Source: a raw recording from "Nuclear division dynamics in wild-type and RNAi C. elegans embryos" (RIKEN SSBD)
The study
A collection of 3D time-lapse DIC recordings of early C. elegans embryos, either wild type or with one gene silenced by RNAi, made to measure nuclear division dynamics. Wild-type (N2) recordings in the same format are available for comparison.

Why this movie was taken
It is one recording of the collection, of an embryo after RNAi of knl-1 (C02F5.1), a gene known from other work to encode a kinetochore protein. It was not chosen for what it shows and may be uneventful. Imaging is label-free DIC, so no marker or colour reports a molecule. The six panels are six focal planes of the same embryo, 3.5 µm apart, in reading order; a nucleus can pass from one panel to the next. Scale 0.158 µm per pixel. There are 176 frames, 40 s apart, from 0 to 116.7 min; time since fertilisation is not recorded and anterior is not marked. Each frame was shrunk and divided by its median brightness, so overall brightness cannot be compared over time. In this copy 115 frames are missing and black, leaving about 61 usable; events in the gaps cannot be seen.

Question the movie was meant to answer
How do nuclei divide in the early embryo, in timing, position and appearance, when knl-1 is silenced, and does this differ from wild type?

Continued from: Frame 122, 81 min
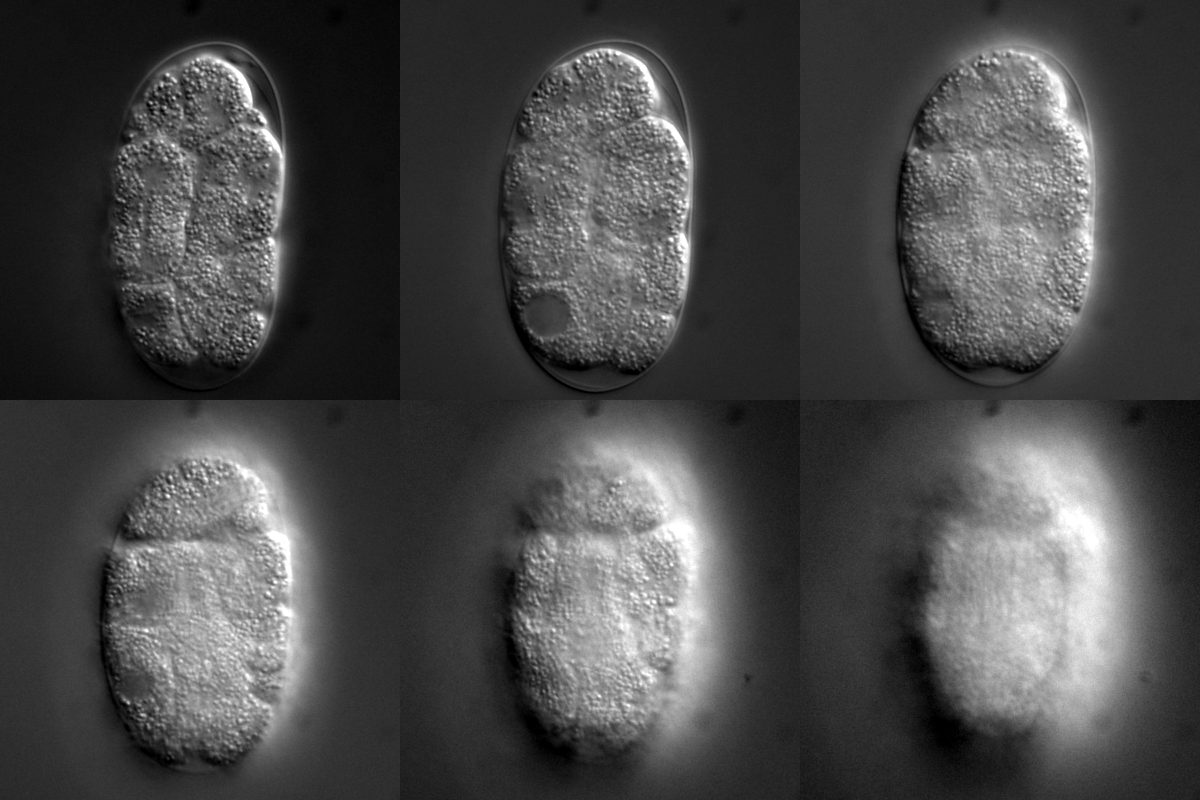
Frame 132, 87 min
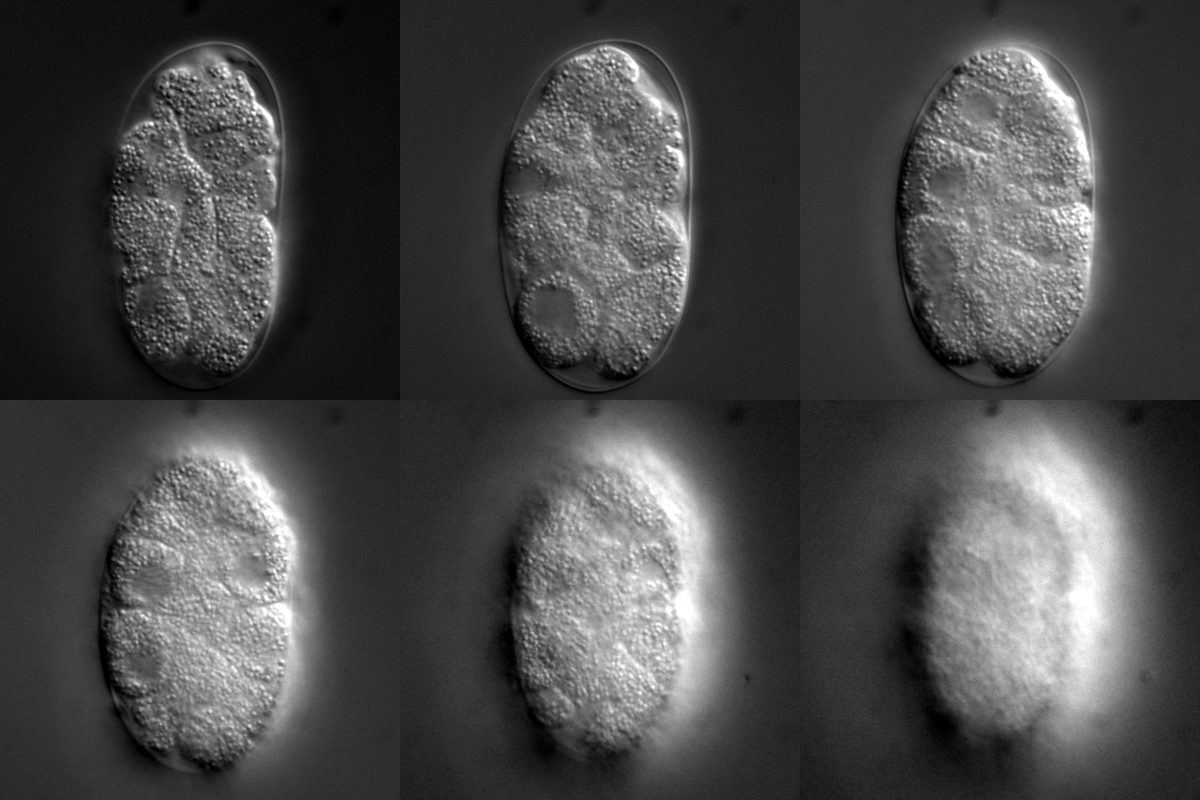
The embryo has probably completed much of another cleavage round, and several cells are rebuilding nuclei. Through the middle planes, the broad, poorly divided regions of 81 min have given way to smaller cells with curved walls. Several, especially along the flank anterior to the posterior flank cell, hold granule-poor patches about 4–6 µm wide. Their vague, irregular borders fit young or abnormally packaged nuclei after knl-1 RNAi, but spindle or aster cytoplasm could look similar.

The long, box-like E/MS candidate was replaced by 83 min with two rounded profiles, one anterior to the other, with an indentation between them that persists at 87 min. This supports cytokinesis along its elongated axis, although furrowing fell between frames and segregation remains unseen.

Deeper, the wall behind the anterior cap is gone, and a new transverse boundary lies about 10 µm further posterior, so division and respreading have reorganised these contacts.

The posterior flank nucleus has swollen to about 7 µm but remains recognisable, with a softer edge, suggesting late interphase or prophase. That cell is therefore still out of step. The posterior cleft has deepened as its flanking cells round apart.

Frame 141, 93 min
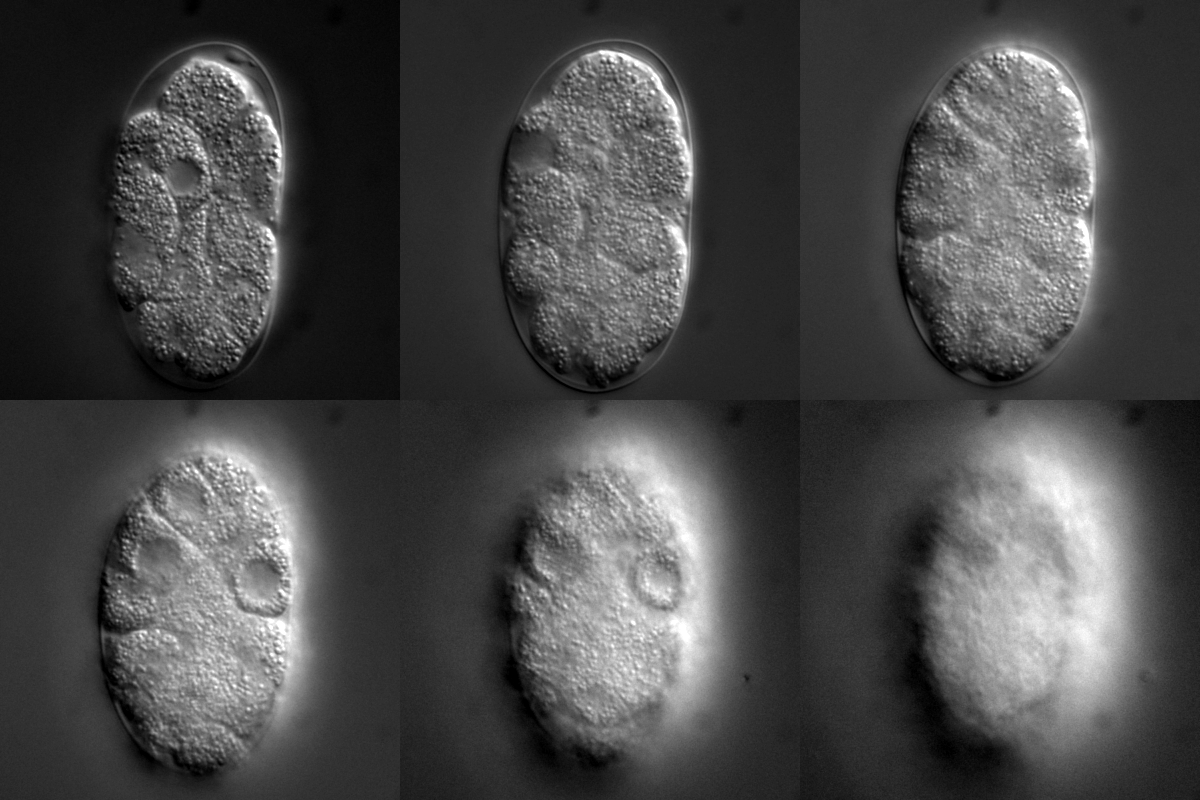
Most cells that divided before 87 min have returned to interphase, while the lagging posterior flank cell has entered mitosis and is probably cleaving. Its 7 µm nucleus shrinks to an oblique clear streak by 90 min and is gone by 91 min, replaced by granular cytoplasm crossed by oblique lines. By 93 min a notch separates two rounded lobes along that flank, and a short transverse wall appears in the shallowest plane, which fits cytokinesis roughly across the long axis. Chromosome segregation remains unseen.

The vague patches in the more anterior flank cells have become crisp, round nuclei about 5–6 µm across, some ringed by granules. Import into rebuilt envelopes would explain this, so several of the irregular patches at 87 min were probably young nuclei rather than permanently abnormal ones. The anterior E/MS candidate profile differs: it holds a round nucleus about 5 µm across and, nearer the flank and one plane deeper, another about 7 µm across, with no wall visible between them. One daughter therefore probably has two unequal nuclei, as expected if chromatin was scattered without KNL-1, while many other knl-1 RNAi cells show only one. Normal size does not show correct chromosome number.

Deeper, a distinct oblique wall now separates two nucleated anterior cells, and the posterior cleft has largely closed, probably through respreading.

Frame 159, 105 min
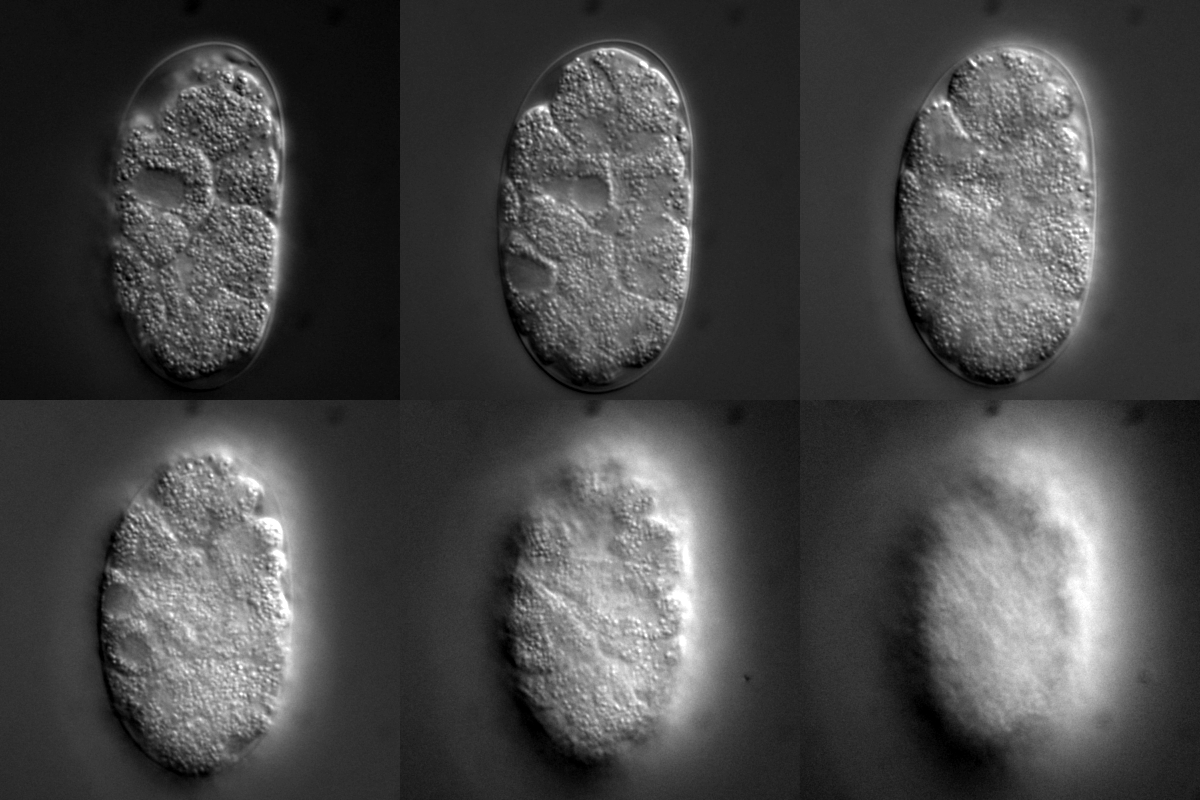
Several anterior cells, probably AB descendants, have entered another mitosis together, and at least some have probably cleaved. Their three deep nuclei are still round and crisp at 95 min. By 99 min the flank nucleus has given way to a granule-lined clear zone stretched along the embryo's long axis, as expected after envelope breakdown and spindle elongation. By 105 min that zone is gone and small lobes scallop the flank, suggesting cleavage or blebbing; daughters and chromosomes cannot be resolved. Deeper, a long oblique wall forms as neighbours respread.

In shallower planes, the anterior E/MS candidate still holds two nuclei, which approach each other from 96 min and by 99 min abut across a sharp line, like the paired nuclei in P1 earlier. By 105 min a single stretched clear zone, about 9 µm long and with a fairly sharp border, lies across the embryo in their place. The two nuclei may have fused, or re-formed together after a division in the gap; a spindle is possible but would not normally keep so sharp an edge. A posterior flank cell gains an angular clear area 5–6 µm wide, probably a rebuilt nucleus.

The anterior cells separate by a cleft, while the posterior notch seen at 99 min closes again, so contacts keep remodelling.

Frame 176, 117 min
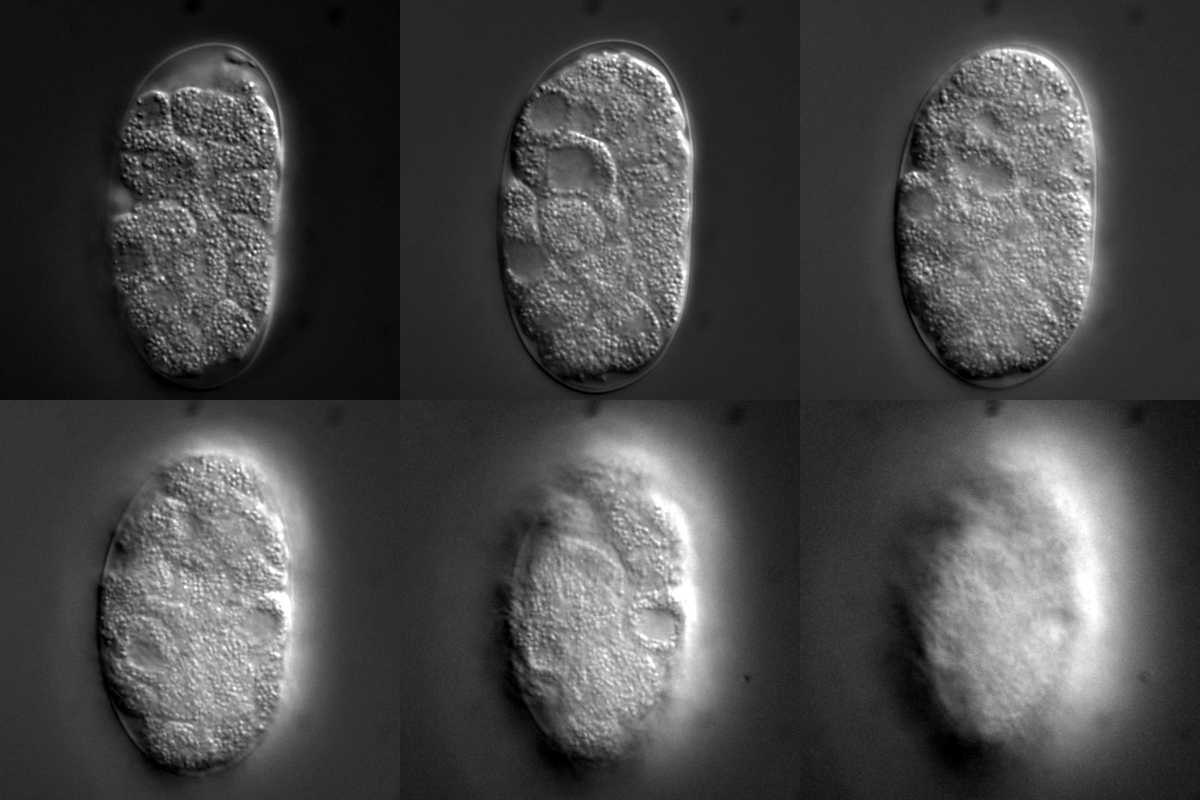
Many cells are now in interphase. Most anterior cells have probably finished the mitosis of 99–105 min, since new round nuclei about 4–6 µm wide have appeared since 111 min along the anterior and lateral flanks where lobes and granular cytoplasm were. A deep flank cell now holds a crisp, granule-ringed nucleus about 6 µm across. The divisions themselves fell in gaps.

The stretched clear zone of 105 min remains in every usable frame. It was about 10 µm long and 7 µm wide from 108 to 115 min, became blockier and about 8–9 µm long by 117 min, and reaches one plane deeper. Its sharp edge over 11 minutes rules out a passing spindle and shows one enlarged, misshapen interphase nucleus. At this time after pseudocleavage or first mitosis, the largest nuclei measured in three wild-type recordings were about 4–5.5 µm, so uneven chromatin inheritance or nuclear fusion without KNL-1 is a likely cause, although lineage and cycle stage also affect size.

Between 115 and 117 min the anterior cells flatten away from the eggshell and a large deep cell gains a sharp arched wall, so contacts still remodel. The recording thus ends with cleavage continuing despite abnormal nuclei; chromosome content remains unknown.

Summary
A one-cell embryo uses cortical polarity to divide unequally, spindles to share chromosomes, and staggered cell cycles to separate lineages. Here the zygote was in pseudocleavage at 0 min. Its pronuclei met by 5 min, centred and rotated by 7 min, and its spindle was already about 22 µm long at 8.7 min. The furrow was half closed at 13 min, giving AB and P1 by 16 min. AB entered cytokinesis at 28 min and P1 divided by 31 min, producing a normal-looking four-cell diamond.

Nuclei recovered less regularly. P1 held two adjoining nuclei until 25 min, and the sisters ABa and ABp had very unequal nuclear areas at 38 min. Cleavage nevertheless continued. AB daughters probably divided at 41–46 min, and EMS was furrowing at 51–53 min with a granule-free zone through the constriction. Three nuclei then clustered at that site; a wall reached them until 66 min but was gone by 68–71 min. Further AB rounds probably occurred around 63–68, 79–87 and 99–111 min. At 117 min many cells were in interphase. Polarity, division order and furrowing therefore persisted while nuclear packaging looked abnormal. Later lineage names are tentative because cells rearranged and the embryo probably rolled.

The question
The movie answers this partly. Early timing and position match wild-type recordings in the same format: an unequal first division, 14–15 min from half-closed first furrow to AB furrow (about 12–17 min in two wild-type embryos), AB ahead of P1, and a diamond at 31 min. Appearance differed. The first spindle was longer than wild type early on (22 against 14–16 µm more than 4 min before the furrow was half closed), which fits premature pole separation. P1 had paired nuclei where wild-type cells had one, ABa and ABp were mismatched (38 min), one presumed E/MS descendant had two unequal nuclei (93–99 min), and the largest nucleus at 117 min averaged about 7 µm, against about 4–5.5 µm in three wild-type embryos. These fit missegregation without KNL-1. However, many later nuclei were single and round (93 min).

Anaphase onset fell in gaps, pole separation rests on one frame, and DIC did not resolve chromosomes. Missegregation itself and precise cycle lengths therefore remain untested, as does knockdown strength.

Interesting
1. EMS cytokinesis may have failed. A nearly complete furrow at 52.7 min, a wall ending at the nuclear chain at 63–66 min, its loss by 68–71 min and one region entering mitosis at 78 min all fit regression around trapped chromatin. In other C. elegans embryos, unresolved bridges can cause such failure (PMC5820297). Confidence is moderate, because the wall could have tilted away. Histone and membrane markers, imaged continuously, would distinguish these.

2. The posterior flank cell kept an intact nucleus from about 73 to 88 min while others divided, then probably cleaved by 93 min. Its delay could reflect lineage, since it may not descend from AB, or a checkpoint responding to abnormal chromosomes, although KNL-1 recruits the checkpoint protein BUB-1 (PMC6303103), so spindle-checkpoint signalling should be weak. The lag is fairly clear; its cause is not. Lineage tracing with a cell-cycle reporter, against wild type and with chk-1 co-depletion, would test it.

3. The blocky nucleus appears where two nuclei abutted at 99 min, and persists from 105 to 117 min. It may be a fusion of the two, or have re-formed around their pooled chromatin after an unseen mitosis. Confidence is fairly high for size, low for ploidy. Quantitative DNA staining and lamin imaging would test this.

